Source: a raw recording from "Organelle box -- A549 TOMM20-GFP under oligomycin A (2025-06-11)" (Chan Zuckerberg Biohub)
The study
Live, uninfected A549 human lung adenocarcinoma cells, GFP-tagged at the endogenous TOMM20 gene, were given oligomycin A (0.5 or 5 µM), which blocks mitochondrial ATP synthase, or DMSO vehicle, 3 h or 21 h before the first frame. Six wells, nine fields each; fields of one well may overlap and are not independent replicates.

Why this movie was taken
It is one vehicle-control field (DMSO, no oligomycin), for comparison with the 21 h oligomycin wells; it was not chosen for what it shows. Top left: TOMM20-GFP (mitochondrial outer membrane), a maximum projection that may not span the cells' whole depth. Top right: brightfield, one plane. Bottom left: nuclear stain. Bottom right: merge, GFP green, nuclear stain magenta. Spinning-disk confocal, 0.349 µm per pixel. Only 3 frames, at 21, 22 and 23 h after DMSO, so cells can move, divide or detach unseen between them. Contrast is fixed across movies, with gamma 0.7; the brightest parts can saturate. Bleaching, drift and focus are uncorrected. The virtual-stain channels are not shown.

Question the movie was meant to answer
In vehicle-treated cells, what do the mitochondrial network, nuclei and cell outlines look like, and do they change between hourly frames?

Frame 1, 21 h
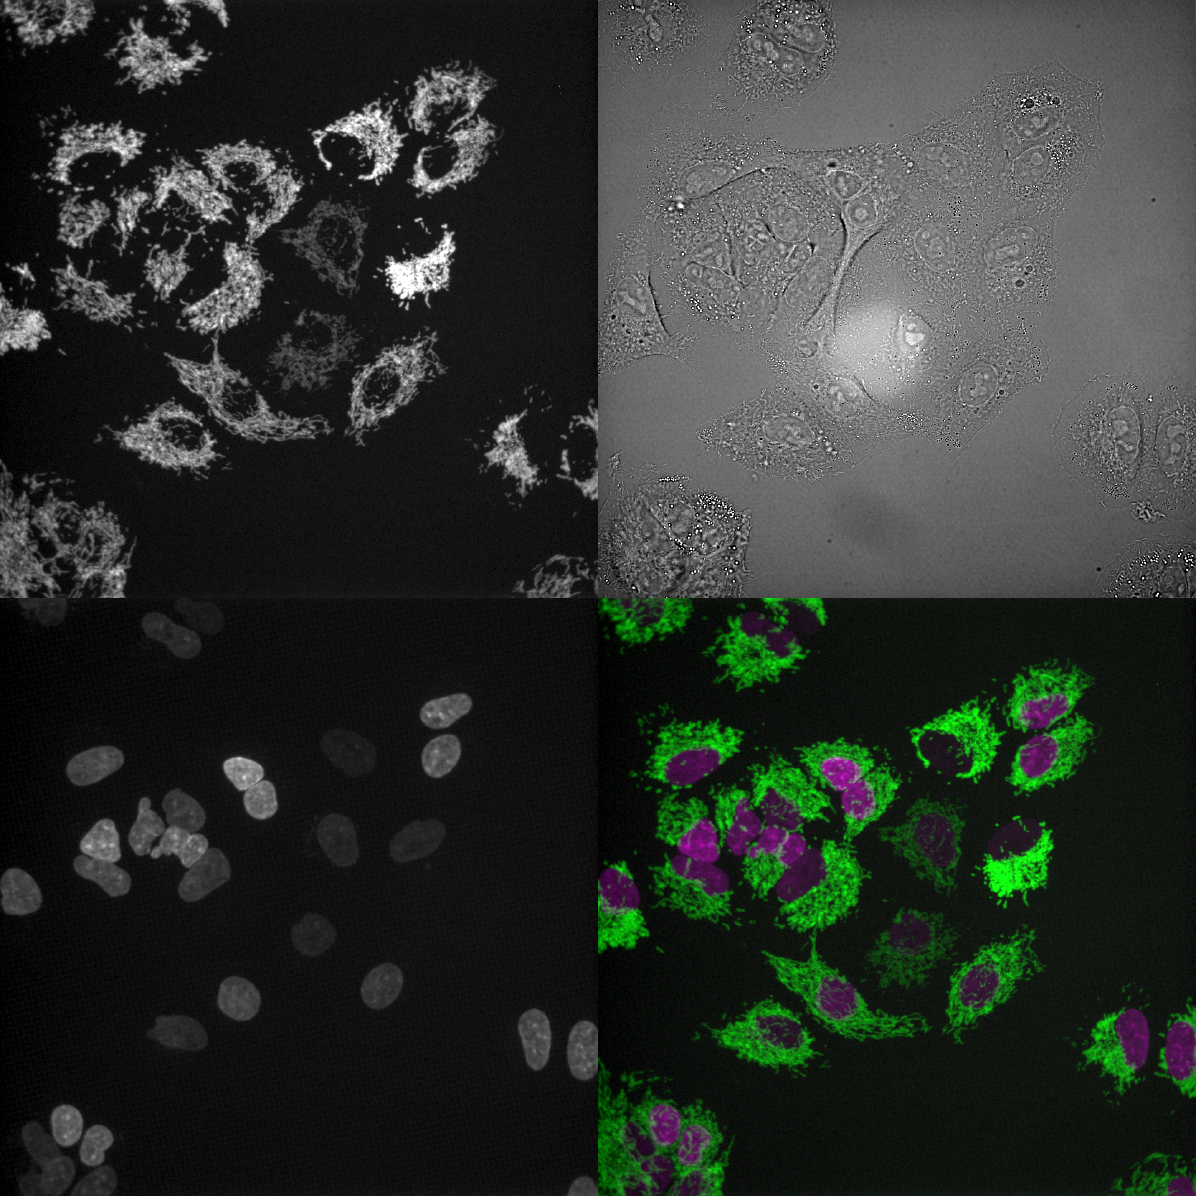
These are A549 lung carcinoma cells, whose mitochondria form a shared, constantly remodelled population: fusion joins tubules, DRP1-driven fission divides them, and microtubule motors distribute them. TOMM20 is a receptor of the outer-membrane complex that imports nuclear-encoded proteins, so the GFP tag outlines the organelles but does not report their membrane potential or ATP output. In the treated wells, oligomycin stops ATP synthase from using the proton gradient; in other cells such stress can fragment the network, while glycolysis often keeps glucose-fed cells alive. This vehicle field supplies the baseline.

After 21 h in DMSO, most cells are flat and spread, singly or in islands, and their mitochondria are threads and short rods packed around the nucleus, thinning toward the periphery. A spindly cell below the central island holds long tubules running out along its processes, probably following microtubules. Not every cell fits this pattern: one has a bright, compact mass on one side of its nucleus, and two are dim, probably reflecting differences in tagged-protein expression, mitochondrial mass or cell thickness. The nuclei look interphase, with nucleoli in brightfield and no clear mitotic figures; some in the crowded island are lobed or overlapping. Stain intensity varies, through dye uptake, DNA content or focus. Fusion and fission balance cannot be judged from one frame.

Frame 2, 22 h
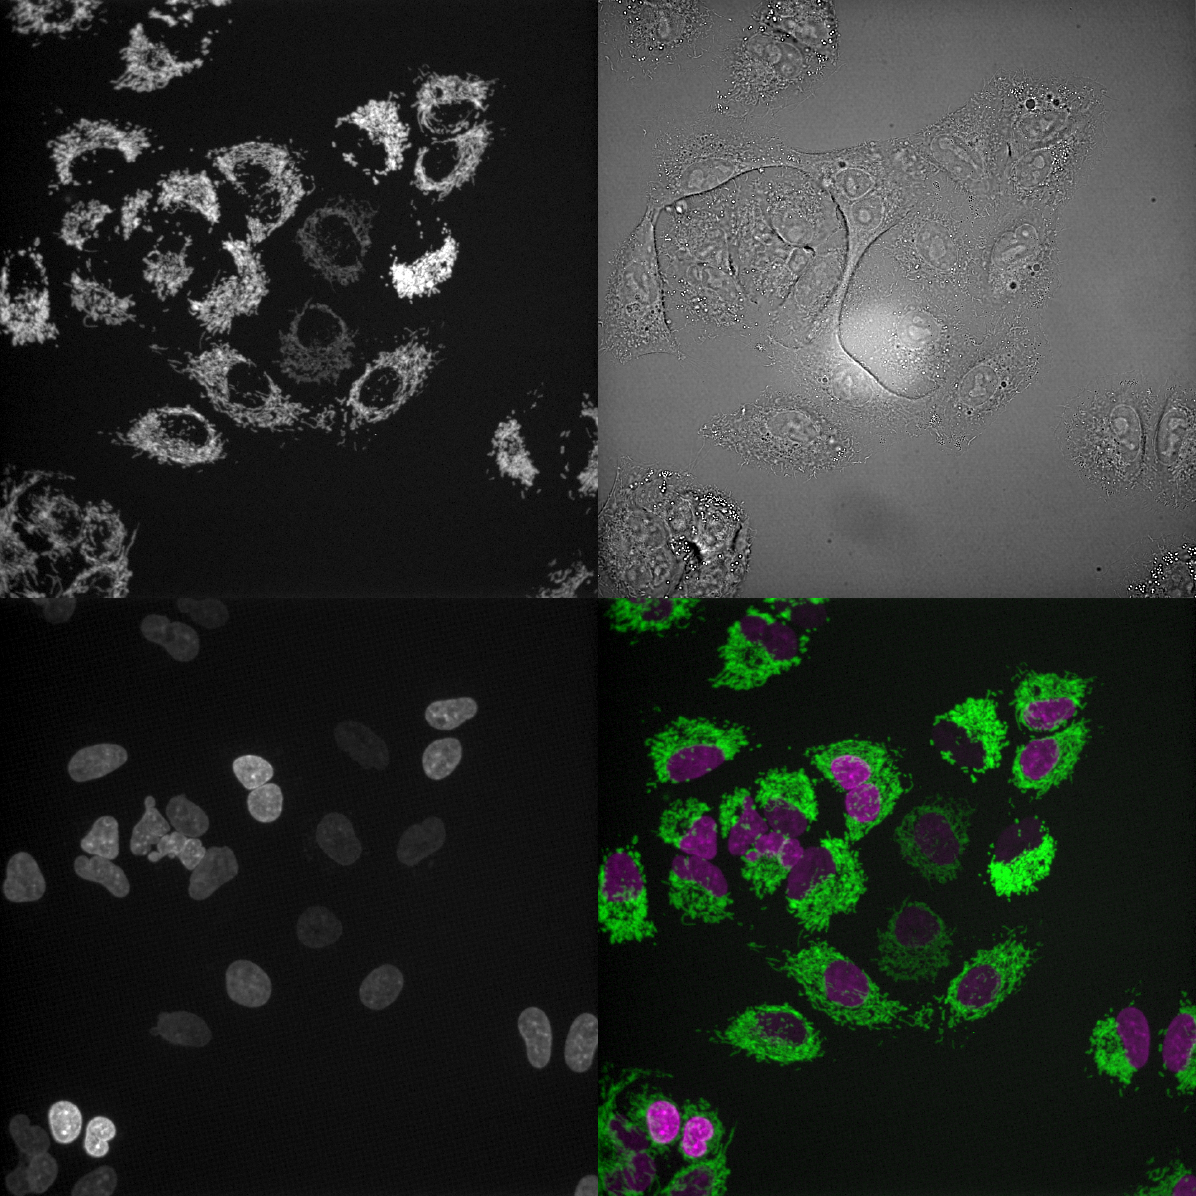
The cells begin to draw in their edges rather than spread, and their mitochondrial networks already loosen. Around the right-hand pair and the upper-right pair, the smooth border of the thin lamella has turned faint and ragged, with fine fibrils at its rim that are probably retraction fibres. The spindly cell below the island has withdrawn the thin process that reached toward the island, while its nucleus covers about 14% more area, probably from flattening. Its long tubules have given way to shorter pieces near the neighbouring cell. Across the field, free mitochondrial ends per length rise by about a tenth and TOMM20 signal falls by about 13%; fission, bleaching or tubules leaving focus could contribute. The two dim cells keep fine tubules, the upper in a rounder perinuclear ring, the lower mostly to one side, and remain dim, so a lasting difference between cells fits better than momentary focus.

In brightfield, dark concave margins partly present at 21 h have lengthened around the island, and an arc now skirts the lower dim cell; tension along edges or overlaps could give this. In the lower-left cluster, two nuclei stain more than twice as strongly beside a new dark crevice. Their areas have not shrunk and their total signal rises, so chromatin compaction alone does not fit; extra dye uptake or retention is likelier, with cell rounding or focus possibly adding. Other nuclei in that cluster stay dim. Neither mitotic chromosomes nor nuclear fragmentation is clear, and no division or cell loss is evident.

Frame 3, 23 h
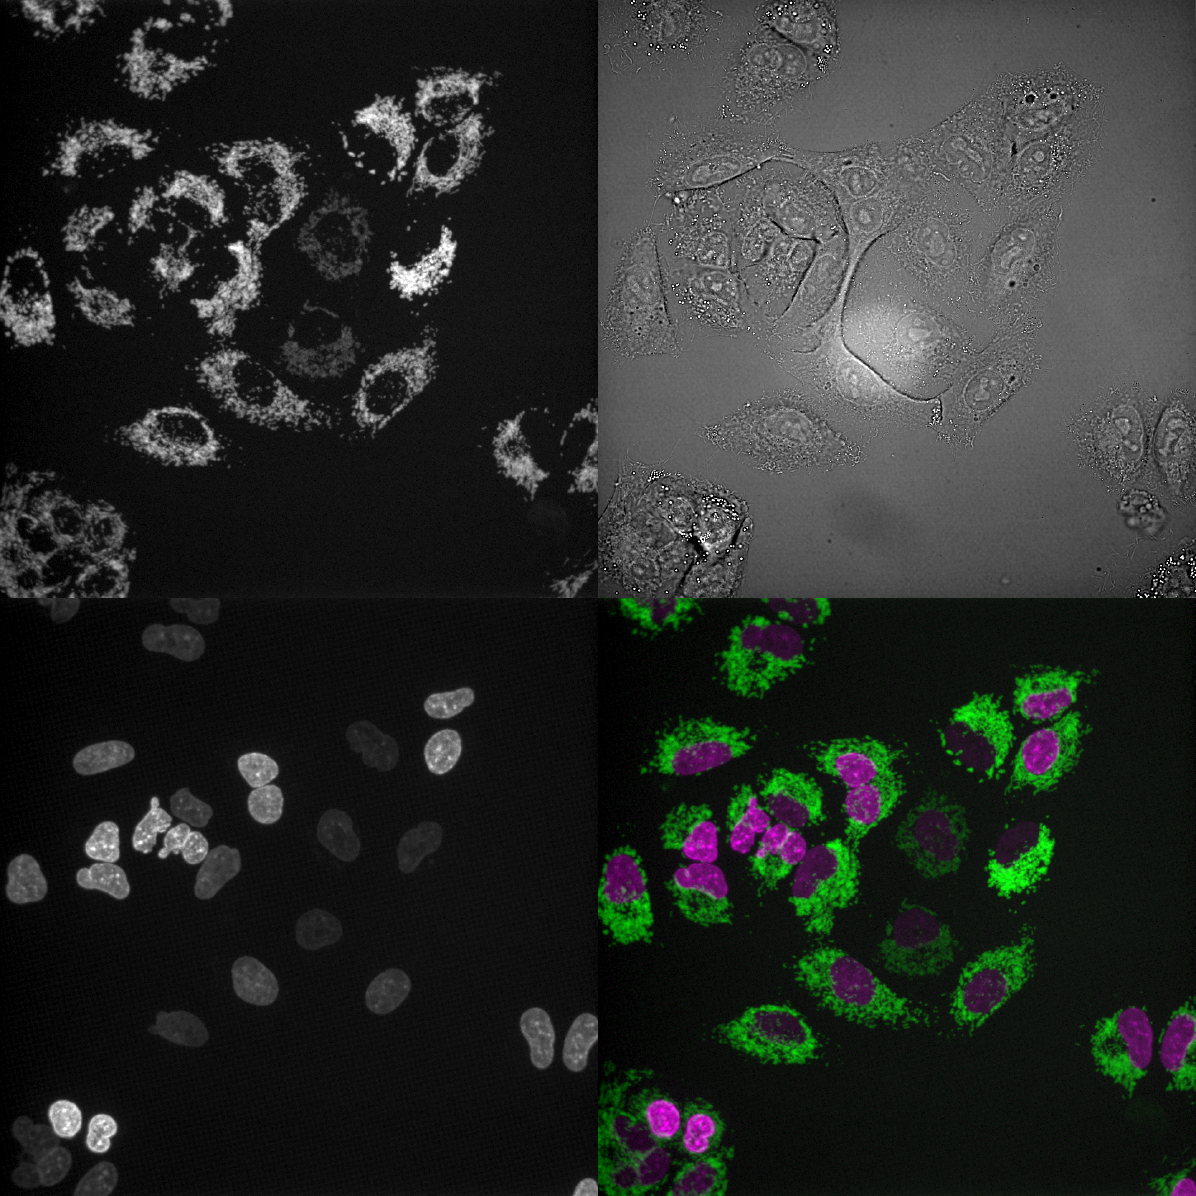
The mitochondria are now more fragmented across most of the field: threads seen at 22 h have given way to short rods and dots, and the dim cells have lost most of their fine tubules, though the lower one keeps a long thread over its nucleus. Free mitochondrial ends per length are up by about a quarter since 21 h and TOMM20 signal is down by about a quarter. Bleaching or slight defocus could hide faint tubules, but would not by themselves create so many ends, so real shortening probably contributes. Fission outpacing fusion, perhaps from imaging or dye stress, could do this. A punctate network in this experiment cannot by itself be credited to oligomycin.

Edge retraction continues. The cell at the left margin has pulled away from its upper neighbour, leaving a thin strand where a continuous arch joined them at 22 h, and fine fibres now lie outside the shrinking cell at the lower right. In the crowded island, four nuclei about double their stain and show bright chromatin foci, and existing dark crevices beside some have lengthened. One of the upper-right pair and the nucleus at the lower-right edge also brighten, while widely spread cells hardly change. Nuclear areas are little altered, so more dye per nucleus, in cells that are retracting or thickening, fits better than compaction. No mitotic figure or clear fragmentation is seen.

A rounded, granular body with no visible nuclear stain and barely any TOMM20 lies below the right-hand pair. A smaller granular patch lay there at 21 h and was absent at 22 h, so it is probably drifting dead-cell debris.

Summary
A549 cells continually reshape their mitochondria through fusion, fission and transport along the cytoskeleton. TOMM20-GFP outlines these organelles but does not report ATP production or membrane potential. At 21 h in DMSO, most cells were spread, with threads and short rods around interphase-looking nuclei. By 22 h, thin lamellae were drawing in and the spindly cell below the island had withdrawn a process and lost its long tubules. Smooth, dark cell margins, already partly present at 21 h, had lengthened, probably marking edges under tension or overlaps. By 23 h, short rods and dots predominated, free mitochondrial ends per length had risen by about a quarter, TOMM20 signal had fallen by about a quarter, and the left-hand cell had pulled away from its neighbour. Strong nuclear staining arose in two cells of the lower-left cluster by 22 h, then in four island cells and a few others by 23 h, often beside crevices. Most cells kept their positions and nuclei. No division or loss of a tracked cell was clear, although probable dead-cell debris lay beside the right-hand pair at 21 h and 23 h.

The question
The movie answers this partly. The 21 h frame shows a baseline of mostly perinuclear threads and rods, largely oval nuclei with some lobed ones in the island, and thin, spread cells. All three change over the next two hours: edges retract, some nuclei take on more stain, and mitochondria progress from threads toward dots. Two other vehicle fields of this well, a vehicle well at 3 to 5 h and 21 h oligomycin fields at both doses show the same direction of mitochondrial shortening and TOMM20 loss, and most also gain nuclear stain. The shared change therefore follows the imaging session rather than hours in DMSO or the drug; light, dye or conditions on the stage are the likely causes, untested here. In other cells, fluorescence excitation can cause edge retraction (PMC4686977) and intense illumination can swell and round mitochondria (PMC8161535). Treated and vehicle cells are best compared at the first frame, or against time-matched controls. True fission is not proven, though blur and dimming alone do not reproduce the rise in free ends. Three hourly frames of one field cannot give fission rates or represent the well, and no DMSO-free or unilluminated sample is available.

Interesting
1. Nuclear staining rises in neighbouring cells, often as crevices deepen beside them, at 22 h in the lower-left cluster and at 23 h in the island and one of the upper-right pair. Total signal per nucleus about doubles without shrinkage, so dye uptake or retention fits better than compaction. A549 cells vary in ABCG2, which exports Hoechst (PMC5113006); if this stain is similar, failing export could contribute, but this is a guess. The association is moderately secure, its cause uncertain. Combine z-stacks with a membrane-impermeant dye and a caspase reporter, varying light, nuclear dye and an ABCG2 inhibitor.

2. Two touching nuclei in the upper island stay paired within one mitochondrial arc in all frames. This could be a binucleate cell or two close daughters; I favour binucleate, with low to moderate confidence. A membrane marker and earlier imaging would tell.

3. Two neighbouring cells stay dim in TOMM20, while another keeps a bright mass on one side of its nucleus. Persistence over 2 h is clear and suggests lasting differences in tagging, mitochondrial mass or cell thickness, with the cause unknown. Anti-TOMM20 immunostaining, a second mitochondrial marker and z-stacks could separate these.

